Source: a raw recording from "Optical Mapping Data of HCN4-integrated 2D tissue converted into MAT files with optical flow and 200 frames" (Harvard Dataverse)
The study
The deposit holds 25 high-speed optical mapping recordings of cultured 2D cardiac tissue described as HCN4-integrated (HCN4 is a pacemaker channel), processed in Matlab with optical-flow variables, which are not shown here. The project README lists neonatal rat ventricular cardiomyocytes and calcium imaging; both are inferred to apply.

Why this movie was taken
It is one recording of the series, not chosen for its content. Code 0 is undocumented, perhaps a dish or camera position; it is unconfirmed that this position held living, labelled tissue, and it may be empty. Grey level is the authors' normalised signal: brighter means higher calcium (inferred). It shows change over time, not anatomy or single cells. The baseline was removed, apparently by a temporal high-pass filter, so darkening after a bright phase can be a filter effect; dark grey can be resting tissue or no tissue. A 3 x 3 pixel spatial filter is listed. The 300 frames are each the mean of two stored frames (201-800 of 4000), 164 x 164 px enlarged 2x, at fixed contrast. Fine grain and faint whole-field flicker may be instrumental. Frame rate, scale, indicator, HCN4 cell location and any pacing or drug are unknown.

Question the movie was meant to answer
Does the signal change across the field over time, and if so, where and in what pattern?

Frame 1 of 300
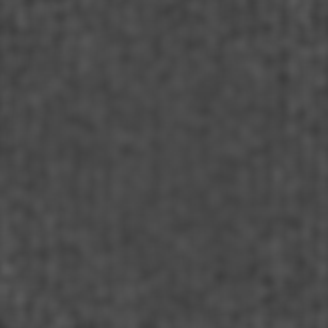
The system, if this position holds tissue, is a sheet of cultured heart muscle, probably neonatal rat ventricular cardiomyocytes, with the pacemaker channel HCN4 built in at sites we don't know. In such sheets, an action potential opens L-type calcium channels, and the entering calcium triggers ryanodine receptors to release far more from the sarcoplasmic reticulum. Cytosolic calcium rises and the cell contracts, until SERCA and the sodium–calcium exchanger clear it again. Gap junctions carry depolarising current to neighbours, so a beat normally crosses the sheet as a calcium wave. HCN4 passes an inward current at negative voltages, which can push resting cells toward threshold; in other work this promotes spontaneous beating. The recording can therefore show whether calcium rises, where it starts and how it spreads.

No calcium wave is crossing the field at this moment: the normalised signal is low and nearly uniform, with only faint mottling at the scale of filtered noise, and no front or focus stands out. Coupled myocytes resting between beats would look like this, but so would silent or unlabelled cells, or an empty dish. Because the baseline has been removed, one frame cannot separate these; an organised, travelling rise in later frames would be evidence for living, coupled tissue.

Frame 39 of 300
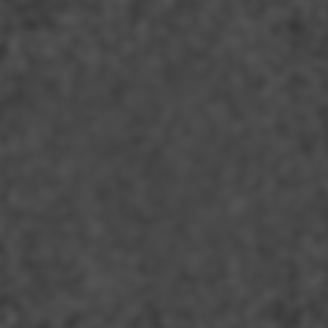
No calcium wave passes through the field over this stretch: the signal stays low, and the faint mottling rearranges from moment to moment without any patch holding its place, growing or handing its rise on to a neighbour. A coupled sheet in mid-beat should look different, because gap-junction current would recruit adjacent myocytes and give a coherent brightening many cells wide. The only coherent changes are small lifts of the whole field, as at frames 2 and 24, each gone within two or three frames.

If living tissue is here, its cells are probably between beats, with calcium held in the sarcoplasmic reticulum and any HCN4 current not yet bringing enough cells to threshold. Slow diastolic depolarisation would in any case be largely invisible to a calcium signal until an action potential fires. Without a known frame rate, this quiet period can't be called long or short for a heart cell. Silent, unlabelled or absent tissue remains equally possible.

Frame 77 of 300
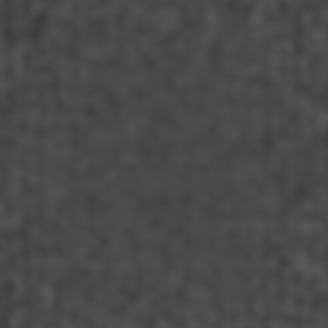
Any tissue at this position still shows no beat: no calcium rise starts, spreads or decays between frame 39 and frame 77, and even the area that varied most only exchanges one faint mottle for another. The small overall lifts and dips in signal come and go across the field without a leading edge, so they fit instrumental flicker better than gap-junction recruitment of neighbouring myocytes.

The lack of a slow decline says little by itself, because the time filter seems to remove most changes lasting tens of frames, including a slow clearance of calcium by SERCA and the sodium–calcium exchanger. The same filter should leave a dark undershoot over activated tissue after a large transient, and no such trough crosses the field, so there is no sign that a wave was missed. Living cells would then be resting, with any HCN4 current not bringing the sheet to threshold. Unlabelled cells or an empty dish would look the same, and each further quiet stretch makes regular, rapid beating here less likely.

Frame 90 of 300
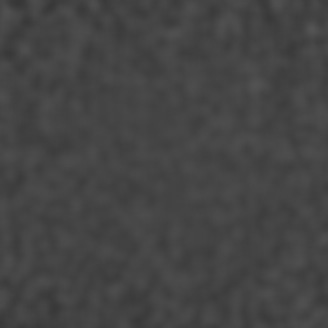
The sheet, if present, still has no beat under way: no group of myocytes shows a calcium rise that persists or recruits its neighbours between frames 77 and 90. The signal is slightly lower everywhere at frame 90, but the dip arrives almost at once across the field, with no edge moving through it, after small ups and downs of similar kind.

Falling cytosolic calcium is a poor explanation. SERCA and the sodium–calcium exchanger would have to be clearing a preceding transient, and none was seen; the recovery would also normally follow the order in which cells had been activated. Instrumental flicker fits better. A baseline filter that uses later as well as earlier time points could also darken the field just before a real rise, but that is a guess that only the following frames can test. Resting cells, unlabelled cells and an empty dish all remain possible.

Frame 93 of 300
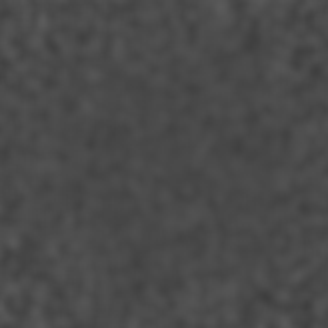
The sheet, if present, still shows no beat. The signal climbs steadily out of its frame-90 dip and ends slightly above its usual level by frame 93. The climb is larger than earlier swings because it starts from an unusually deep dip, but the level it reaches is no higher than earlier flicker has reached. The whole field lifts together: no group of myocytes leads, and no front separates activated cells from resting ones.

A pacemaker site driven by HCN4 would be expected to start a local rise that gap junctions pass outward. Near-simultaneous firing of the whole sheet, for example when conduction is fast relative to the frame interval, could hide that order, but calcium release from the sarcoplasmic reticulum should then give a much larger rise. So small a lift, about 0.03 of a normalised unit from trough to top, still fits instrumental flicker best, although the very foot of a synchronous transient can't be excluded from these frames alone. The earlier guess that the dip was a filter effect preceding a real rise gains no clear support so far. Resting, silent or unlabelled cells and an empty dish all remain possible.

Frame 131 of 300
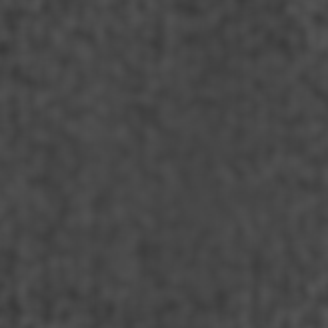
The sheet, if present, goes on without a beat between frames 93 and 131, and this settles one open point. The lift at frame 93 carries on for one more frame, reaching the highest level so far at frame 94, and then falls back across the whole field by frame 95. A synchronous calcium transient should have been carried much further by sarcoplasmic reticulum release, so this was not its foot. A deep dip followed by a brief overshoot is also what a time filter tends to make of a short flicker, and the guess that the frame-90 dip foreshadowed a real beat is weakened. After that the field only rises and falls within the usual range.

Even where the signal varied most, faint patches appear and vanish without recruiting neighbours, so nothing indicates a local HCN4-driven focus whose beat failed to spread. The mottling is somewhat stronger toward the edges than in the centre, which probably reflects noisier, dimmer light there rather than livelier cells. Any living myocytes would be resting below threshold, but subthreshold HCN4 current could still flow unseen by a calcium signal; unlabelled or absent tissue fits equally well.

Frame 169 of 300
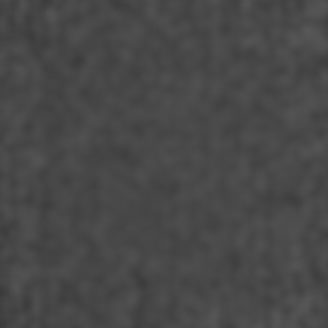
The sheet, if present, stays without a beat from frame 131 to frame 169: no group of myocytes holds a calcium rise or passes one to its neighbours, and the faint patches, even where they varied most, are replaced from one moment to the next.

The long quiet does argue against one kind of activity. In a re-entrant rhythm, such as a spiral wave, gap-junction current keeps re-exciting recovered cells, so labelled tissue around the circuit would nearly always have calcium rising or falling somewhere. Nothing like that shows here, so sustained re-entry in this field is unlikely. A slow pacemaker remains possible, because HCN4-expressing cells could be resting for a long time between beats, and this clip covers only part of the stored recording. Calcium sparks within single cells would probably be lost in the filtered noise. Quiescent, unlabelled or absent tissue still can't be told apart.

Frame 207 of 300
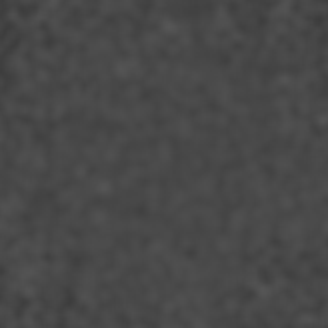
The sheet, if present, still shows no beat between frames 169 and 207. The signal lifts across the whole field at frame 182 and is back the next frame, lifts again at frames 189–190, and makes its clearest move at frames 205–206, a dip nearly as deep as the one at frame 90, from which it has recovered by frame 207. No myocytes lead these changes and no front spreads, so they fit the earlier flicker rather than sarcoplasmic reticulum release and calcium recovery.

There is also no sign of contraction. When calcium binds troponin and myocytes shorten, their movement under a fixed camera often leaves paired bright and dark distortions that recur in the same places. Here the faint patches, including those in the area that varied most, don't hold or return to their positions. This is weak evidence, because mapping experiments often block contraction with a drug and we don't know whether this one did. Resting cells with subthreshold HCN4 current, unlabelled cells and an empty dish all remain possible.

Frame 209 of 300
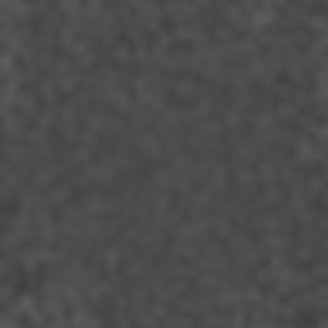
The sheet, if present, shows no clear beat between frames 207 and 209. The signal lifts a little across almost the whole field, somewhat more along one side, but no front separates activated myocytes from resting ones, and the rise is no larger than earlier flicker.

One small, faint patch at that side's margin stays in place from frame 208 to frame 209. A beat entering from cells outside the field could begin this way, with gap-junction current bringing the marginal myocytes to threshold first. Sarcoplasmic reticulum release should then brighten them strongly and recruit their neighbours inward, yet the patch neither grows nor spreads. Two frames are too few to tell a wave's foot from the noisier signal at the edges, so flicker remains the better reading. Resting, unlabelled or absent cells are all still possible; a steep rise moving inward from this margin would change that.

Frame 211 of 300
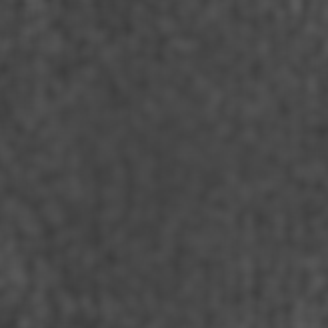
The sheet, if present, still shows no beat, and the possible wave entering from the margin can now be set aside. A real front would have gone on recruiting myocytes inward through gap junctions. Instead the signal slips back down across the whole field by frame 211, and the faint patches seen at the margins in frame 209 are replaced by others elsewhere.

The fall is too small and too uniform to read as recovery from a beat. SERCA and the sodium–calcium exchanger normally take longer to clear calcium than the sarcoplasmic reticulum takes to release it, but the speed of this fall can't be used as evidence, because the time filter would shorten a slow decay. The lack of order does count: cells activated in turn should also recover in turn, and here the lift and the drop both happen across the field together, which suits instrumental flicker better. Resting cells, unlabelled cells and an empty dish remain indistinguishable.

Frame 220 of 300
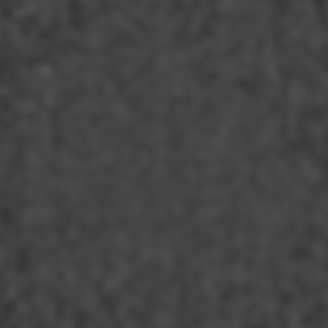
The sheet, if present, still shows no beat between frames 211 and 220. The signal lifts across the field to a small peak at frame 218, holds through frame 219, and then drops everywhere at frame 220 in the sharpest single-frame fall so far. The fall is a little greater toward the edges, with no order that would suggest one group of myocytes recovering before another. The similar dip at frame 90 led to no recognisable beat, only a brief rebound, so this one is probably instrumental flicker too and shouldn't be read as the prelude to a beat.

Poorly coupled myocytes could in principle beat independently, without a travelling wave. Each cell or cluster should then brighten and fade in a fixed place as its sarcoplasmic reticulum releases calcium and SERCA takes it back, but the faint patches here don't keep their positions. Local beating too small or too weak to rise above the noise can't be excluded, and neither can resting, unlabelled or absent cells.

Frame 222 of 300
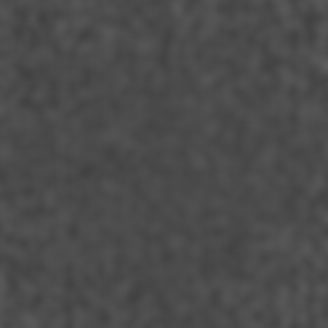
The sheet, if present, still shows no beat between frames 220 and 222. The signal stays low through frame 221, then lifts slightly across the whole field by frame 222, about as much as it fell at frame 220. Field pacing, if used, could bring all the myocytes to threshold together and remove any travelling front. Sarcoplasmic reticulum release should then drive a much larger rise, so a small rebound fits instrumental flicker better, though the next frames must show that it doesn't keep climbing.

One faint patch near a margin holds its place in frames 220 and 221 but is lost by frame 222, just as the field lifts. An HCN4-driven focus would be expected to keep its calcium high while gap junctions recruit its neighbours, so this patch is probably noise. Resting, unlabelled or absent cells all remain possible.

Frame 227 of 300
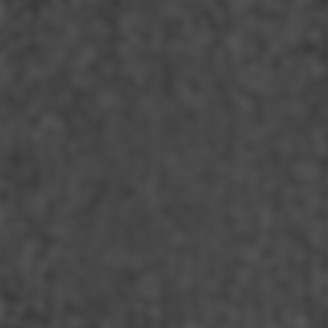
The sheet, if present, still shows no beat between frames 222 and 227, and this settles the question left open at frame 222: the small lift there was not the start of a transient triggered everywhere at once by field pacing. In that case, sarcoplasmic reticulum release would have carried the signal well above its resting level, but it slips back over the next few frames and ends slightly dimmer across the whole field.

A fall spread over several frames superficially resembles SERCA and the sodium–calcium exchanger clearing calcium after a beat. With so small a rise before it and no group of myocytes recovering first, instrumental flicker is more likely; similar runs of steady dimming occur earlier in the clip with no comparable lift before them. Even where the signal varied most, the faint patches don't persist or recruit neighbours. Resting cells, unlabelled cells and an empty dish all remain possible.

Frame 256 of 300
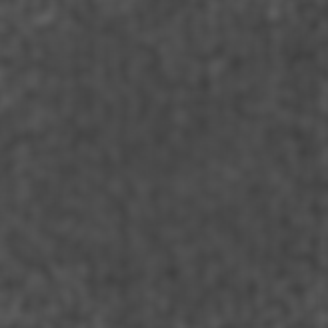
The sheet, if present, still shows no beat between frames 227 and 256. The dimming deepens a little at frame 228 and reverses by frame 229, which fits flicker better than calcium recovery. A second dip at frames 253–254 then rebounds, leaving the signal higher across the field by frame 256, more along one side. The lift is no larger than earlier flicker. No myocytes lead it and no front moves inward, so it is not evidence of sarcoplasmic reticulum release.

If living cells are here, HCN4 alone need not make them beat. In ventricular myocytes generally, the inward-rectifier potassium current holds the resting voltage well negative, and in a modelled ventricular cell a large enough inward rectifier cancels the pacemaker current (PMC7984617). Gap junctions also let resting neighbours drain a small focus's depolarising current (PMC6864514). HCN4-expressing cells could therefore stay below threshold, although neonatal rat ventricular sheets often beat spontaneously without any added channel (PMC6864514). This is a guess: nothing here shows such cells, and unlabelled or absent tissue would look the same.

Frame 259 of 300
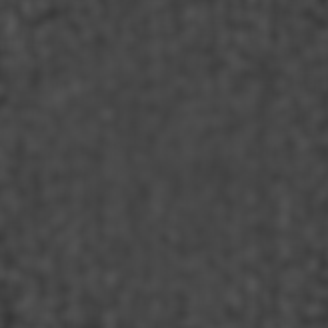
The sheet, if present, still shows no beat between frames 256 and 259. The lift noted at frame 256 doesn't build into a transient: the signal holds through frame 257, drops across the whole field at frame 258 and stays down at frame 259, within the range of earlier flicker.

One side begins to dim slightly by frame 257 and the opposite margin dims a little further at frame 259, which loosely resembles calcium recovery following the path of a beat. Most of the fall, though, reaches both sides together at frame 258. Myocytes that recover in sequence should first have risen in sequence, too, as gap-junction current reached each in turn and triggered sarcoplasmic reticulum release, and no such rise crossed the field. The difference between sides is no larger than the side-to-side unevenness seen earlier in the clip, so sensor or lighting flicker is the more probable cause. The faint patches don't persist or recruit neighbours. Resting cells, unlabelled cells and an empty dish remain indistinguishable.

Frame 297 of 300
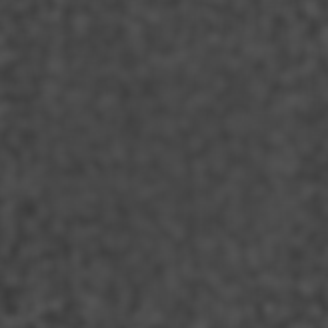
The sheet, if present, remains without a recognisable beat between frames 259 and 297: no group of myocytes shows a calcium rise that lasts, spreads or decays in sequence. The clearest change is another dip of the whole field at frame 265, recovered by frame 267. Even where the signal varied most, the faint patches are soon replaced, and the level ends close to where it began.

The answer for this position is therefore that the signal fluctuates, but without a pattern that points to gap-junction recruitment or a fixed HCN4-driven focus. The evidence is strongest against widespread activity in labelled tissue, whether re-entrant waves or synchronous beats: a rise of about a tenth of a normalised unit over the field should have stood out. It says much less about a slow pacemaker, because the frame rate is unknown and most of the recording lies outside this clip, or about weak beating confined to a small group of cells, especially near the noisier edges. It also says nothing about whether HCN4 works, since its current could flow below threshold without raising calcium. Resting cells, unlabelled cells and an empty dish remain indistinguishable.

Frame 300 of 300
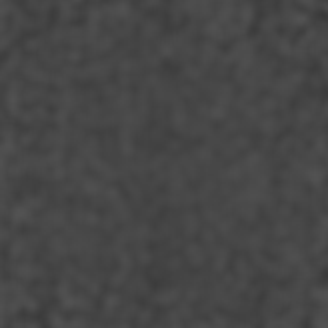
The sheet, if present, ends the clip without a beat. The signal lifts slightly by frame 299 and dims across the whole field by frame 300, with no myocytes leading or recovering first. Even where it changed most, a faint patch that stands out at frame 299 has sunk back into the mottling one frame later without recruiting any neighbour. Its briefness alone would not rule out calcium release, because the time filter shortens slow clearance by SERCA and the sodium–calcium exchanger, but similar patches have come and gone all over the field. Flicker remains the better reading, though the clip stops before showing whether the final dimming reverses, as earlier dips did.

One limit applies to all these notes: "low" signal means little change, not low calcium. Because the baseline was removed, myocytes with steadily raised calcium, such as overloaded or injured cells that no longer beat, could look as flat as healthy resting ones. The clip therefore shows no recognisable wave or fixed focus, but cannot say whether cells here are resting, damaged, unlabelled or absent.

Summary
In a cultured heart-muscle sheet, an action potential opens L-type calcium channels, and the entering calcium triggers sarcoplasmic reticulum release. Gap junctions pass depolarisation to neighbouring cells, so a beat normally travels as a calcium wave before SERCA and the sodium–calcium exchanger clear the calcium. HCN4 can push resting cells toward threshold.

If such a sheet lay here, it showed no recognisable beat in any of the 300 frames. From frame 1 to 77 the signal stayed nearly uniform. It dipped at frame 90, overshot slightly at 94 and was back by 95. A dip at 205–206 gave way to a slight lift and a faint marginal patch at 208–209, which recruited no neighbours and were gone by 211. The sharpest change, a field-wide drop at 220 undone by 222, also failed to build, as did those at 253–259 and 265–267, and the clip ended slightly dimmer at frame 300. Flicker explains these changes best. Resting, damaged, unlabelled and absent cells remain indistinguishable.

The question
The movie answers the question partly. The signal does change, but only as shifting mottling and small, nearly simultaneous lifts and dips of the whole field, at most about 0.04 of a normalised unit (frames 90–95, 205–211, 218–222, 253–259, 265–267, 299–300). There is no travelling front, persistent focus or rotating wave, and no consistent delay between opposite sides. The closest candidate for a wave, at frames 208–209, failed to spread by 211. Three other recordings with the same position code show the same kind of mottling and flicker and no wave either, so they supply no beating tissue for comparison.

This argues against widespread calcium waves or synchronous beats in labelled tissue here: a rise of about a tenth of a normalised unit should have stood out. It cannot show whether cells were present or HCN4 worked, and it leaves open rare beats outside this clip and weak beating in a small group of cells. The time filter also appears to remove most slow changes, so a slow calcium rise would be much reduced.

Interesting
1. The mottling is about 1.7 times stronger at the edges than in the centre, and the whole-field flicker is stronger there too. The same pattern in the three other recordings points to the optics rather than to this dish: weaker light or dye signal at the edges probably makes normalised noise larger. Confidence is high for the pattern, moderate for its cause. Raw fluorescence and a cell-free dish would separate light from labelling.

2. No recognisable calcium wave appears in any frame. Living cells could be held below threshold by inward-rectifier current (PMC7984617) and by resting neighbours draining a small HCN4 focus (PMC6864514). I am fairly sure no large wave is visible, but this mechanism is a guess. Pacing would test excitability and labelling; voltage mapping, with and without an HCN blocker such as ivabradine, would test the pacemaker.

3. Part of the flicker repeats every 2.5 frames, at exactly the same period in all four recordings. Living tissue would hardly keep so exact a rhythm in every recording, so this part is very probably instrumental, perhaps from mains power or lighting. It is only 5–8% of the whole-field variation. The slight unevenness between sides (frames 209, 256–259) is likewise no larger than in the other recordings. The true frame rate and a dye-free control would test both readings.

